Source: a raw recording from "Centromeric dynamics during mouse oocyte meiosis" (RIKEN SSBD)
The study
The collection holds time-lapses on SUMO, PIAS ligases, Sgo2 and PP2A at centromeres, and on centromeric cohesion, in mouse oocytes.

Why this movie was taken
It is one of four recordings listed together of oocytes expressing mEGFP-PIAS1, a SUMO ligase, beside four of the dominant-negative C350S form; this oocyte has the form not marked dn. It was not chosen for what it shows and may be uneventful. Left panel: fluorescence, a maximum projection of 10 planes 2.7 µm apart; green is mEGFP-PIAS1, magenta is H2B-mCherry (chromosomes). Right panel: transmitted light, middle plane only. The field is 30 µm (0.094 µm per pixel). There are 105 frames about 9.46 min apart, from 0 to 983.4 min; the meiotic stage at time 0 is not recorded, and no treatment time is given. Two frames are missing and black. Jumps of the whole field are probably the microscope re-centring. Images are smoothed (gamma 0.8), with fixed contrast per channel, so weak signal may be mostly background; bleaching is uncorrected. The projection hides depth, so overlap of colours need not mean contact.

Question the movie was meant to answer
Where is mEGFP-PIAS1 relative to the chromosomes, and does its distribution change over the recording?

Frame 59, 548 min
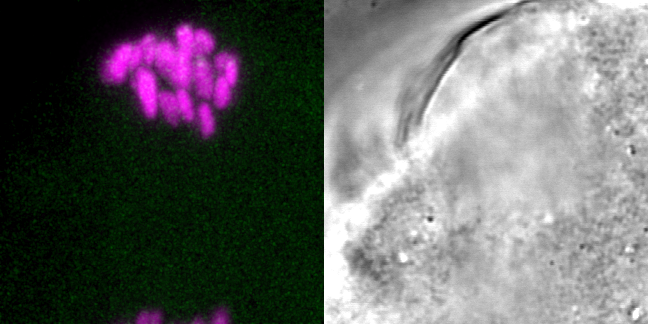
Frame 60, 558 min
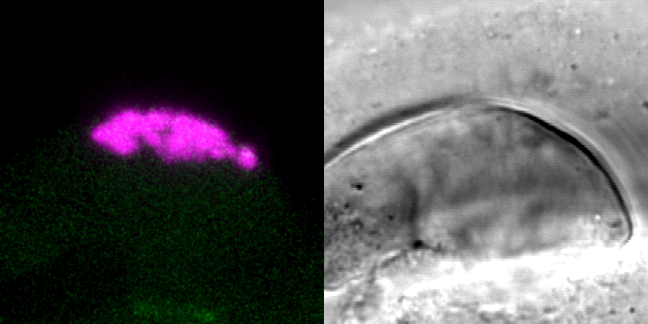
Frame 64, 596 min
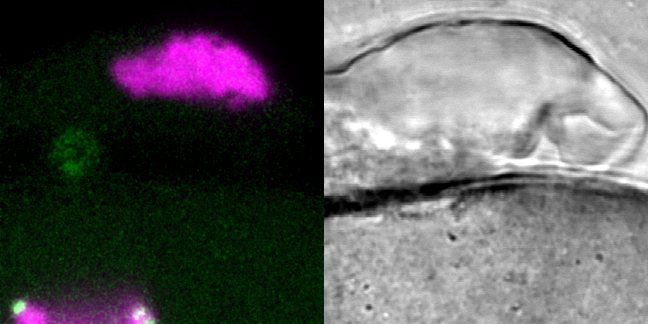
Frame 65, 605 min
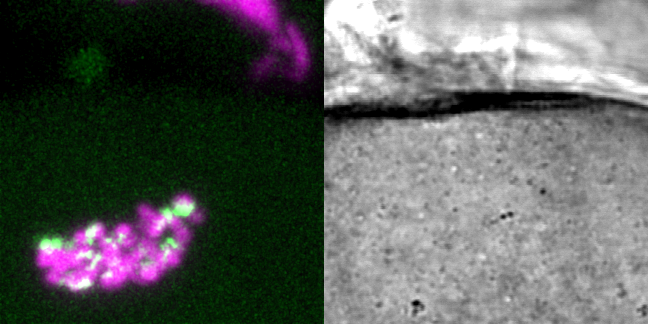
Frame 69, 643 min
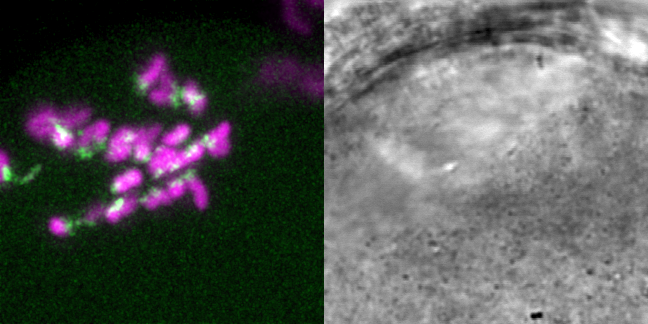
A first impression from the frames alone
PIAS1 gathers on an H2B-free structure between the segregated chromosome sets: a bar, then a disc, then a ring. Seen: a faint mEGFP-PIAS1 bar appears beyond the dyads at 558 min, is a bright disc by 586 min, and is a hollow-looking ring at 596 min, about midway between the two H2B sets. It is dimmer at 605 min. It is brighter than the nearby haze and contains no H2B. Established: the C. elegans PIAS orthologue GEI-17 collects between separating homologues in anaphase I [PMC6679583], and midbodies form where the furrow compacts the central spindle. Inference: a mammalian SUMO ligase may join the midzone and be retained at the midbody, so SUMO could act in polar body cytokinesis, away from chromatin. Alternatives are a pinched-off cytoplasmic fragment filled with PIAS1 haze, an overexpression artefact, or autofluorescence. The background says nothing of a non-chromosomal site.

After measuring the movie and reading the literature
PIAS1 gathers where the polar body pinches off
In both of the two normal-form oocytes seen to divide, the tagged SUMO ligase PIAS1 collected, shortly after the chromosomes parted, in a DNA-free plate between the two sets; in the one oocyte followed further, the plate shrank to a small ring-like disc beside the polar body and faded within about an hour, as a midbody would.

When the first polar body forms, the furrow squeezes the microtubules between the two chromosome sets into a midbody. Is the DNA-free green patch that structure, and does PIAS1 belong there? Three tests are missing and cannot be run here: a midbody or tubulin marker, mEGFP alone, and native PIAS1 staining. Identity and cause are therefore inferred.

Seen. The patch occurs in 2 of 2 non-dn oocytes that divided. In the main movie it is absent in early anaphase (frame 59 is flat between the sets), appears as a plate at frame 60, and in frames 61-65 is 3.6-6.8 times brighter than its dark surround, without H2B. Against oocyte cytoplasm it is only about 1.7-2.7 times brighter. Its long axis falls from 9.7 to 3.9 µm; its signal peaks at frame 62, drops about fourfold by frame 65 and is a trace at 66. A weak ring shows in the radial profiles of frames 62-64; a second measure agrees in 62 and 63 but not 64. Part of the change from bar to disc may be viewing angle in a projection.

L3 shows the plate at frames 57-58, 3.3 times its surround at 58, and none at 55-56. The field then moves away, so the later course is seen in one oocyte only. By eye the L3 plate is some 7 µm to one side of the furrow notches in the transmitted-light plane, which counts against an exact furrow position. L14 and L1 do not divide and show none. Neither of two dn oocytes shows it, but their midzone leaves the field or the division is abnormal, so nothing follows about ligase activity.

Inferred. Stage, place, shrinkage and weak hollowness fit the late central spindle and midbody. MKLP1 takes that route in mouse oocytes but persists (PMC10654508). A pinched-off fragment is unlikely, as the patch begins as a plate, but the modest brightness makes it harder to exclude than I first wrote. Trapping of a tagged, overexpressed protein, or local synthesis, remains open.

The nearest result I opened is C. elegans GEI-17, a PIAS ligase between homologues in early anaphase (PMC6679583); here PIAS1 is missing then and arrives later. SUMO-2/3 is reported only on chromosomes in mouse anaphase I (PMC11496499). A SUMO link to abscission exists through KIF4A in human cells (PMC7390632, abstract). What is left as new is a mammalian PIAS at the polar body cleavage site. The source paper could not be read.

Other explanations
1) Tag or overexpression trapping in a dense midbody, or protein freshly made there (mouse meiotic midbodies are translationally active, PMC10654508; the fusion is presumably expressed from injected mRNA - inference). FOR: no mEGFP-only control. AGAINST: rises in one or two frames and fades within an hour, at about the time PIAS1 loads on chromosomes; weak evidence. About 0.28. 2) Pinched-off cytoplasmic fragment full of haze. FOR: round, lies between egg and polar body; only 1.7-2.7 times brighter than oocyte cytoplasm. AGAINST: still brighter than cytoplasm in a maximum projection, which does not add up depth; begins as a 7-10 µm plate in 2 of 2 oocytes; hollow. About 0.09. 3) Autofluorescent debris. AGAINST: no red; same stage in two oocytes; orderly shape change. About 0.03. 4) Noise, splice, bleed-through or display. AGAINST: six consecutive frames, z 6-12, no red. Below 0.02. 5) Early midzone loading as for GEI-17 in worms. AGAINST: flat between the sets in main frame 59; no patch in L3 55-56. Loading is later.

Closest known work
Nearest, opened: PMC6679583. The worm PIAS orthologue GEI-17, like SUMO, lies between separating homologues in anaphase I of C. elegans oocytes. Same: a PIAS ligase between the sets in an oocyte. Differs: there it peaks in early anaphase; here nothing then, and a later, shrinking plate. Left as new: a mammalian PIAS at the polar body cleavage site. PMC10654508 (opened by passages): mouse meiotic midbody, MKLP1 ring and cap; same place, persists longer; no PIAS or SUMO in the passages seen. PMC11496499 (opened by passages): in mouse anaphase I Aurora B is at midzone and chromosomes but SUMO-2/3 only on chromosomes; speaks against assuming SUMO-2/3 conjugates here. PMC4616058 (opened by passages): SENP3, a SUMO protease, lies between separating chromosomes and the microtubule minus ends at anaphase-telophase I in mouse oocytes, not at the midbody. PMC7390632 (abstract only): KIF4A SUMOylation is needed for efficient abscission in human cells. PMC9913629 (abstract only): Aurora B-SUMO is virtually undetectable at cytokinesis in human cells.

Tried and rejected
Projection and processing: maximum projection over 2.7 µm steps can hide tilt and depth, so bar-to-disc may be partly viewing angle, and overlap or position between sets is known only in xy; the fading could be partly movement out of the stack. It cannot create a patch brighter than cytoplasm. Smoothing and gamma affect ratios and sizes, and the weak ring most; 9.5 min steps hide the onset. Excerpting: frame 58 is missing in the main movie, before the patch. Comparing with the dn form: in L26 the midzone is in view only in early anaphase (frame 46), then at or beyond the edge; L24 divides abnormally and no clear patch was seen between its sets; both have high haze. A blob detector gave 2.05-2.9 in main 60-65 and 2.25 in L3 58, but also 1.3-1.7 elsewhere and up to 2.4 at borders or in dim L26 fields, and only 1.72 in L3 57, so it does not by itself separate the weakest frames. CORRECTED on rechecking: an earlier draft said 3-4 times brighter than either cytoplasm; it is 1.7-2.7 times oocyte cytoplasm, and polar body cytoplasm was not measured separately. Not opened: L22, L23.

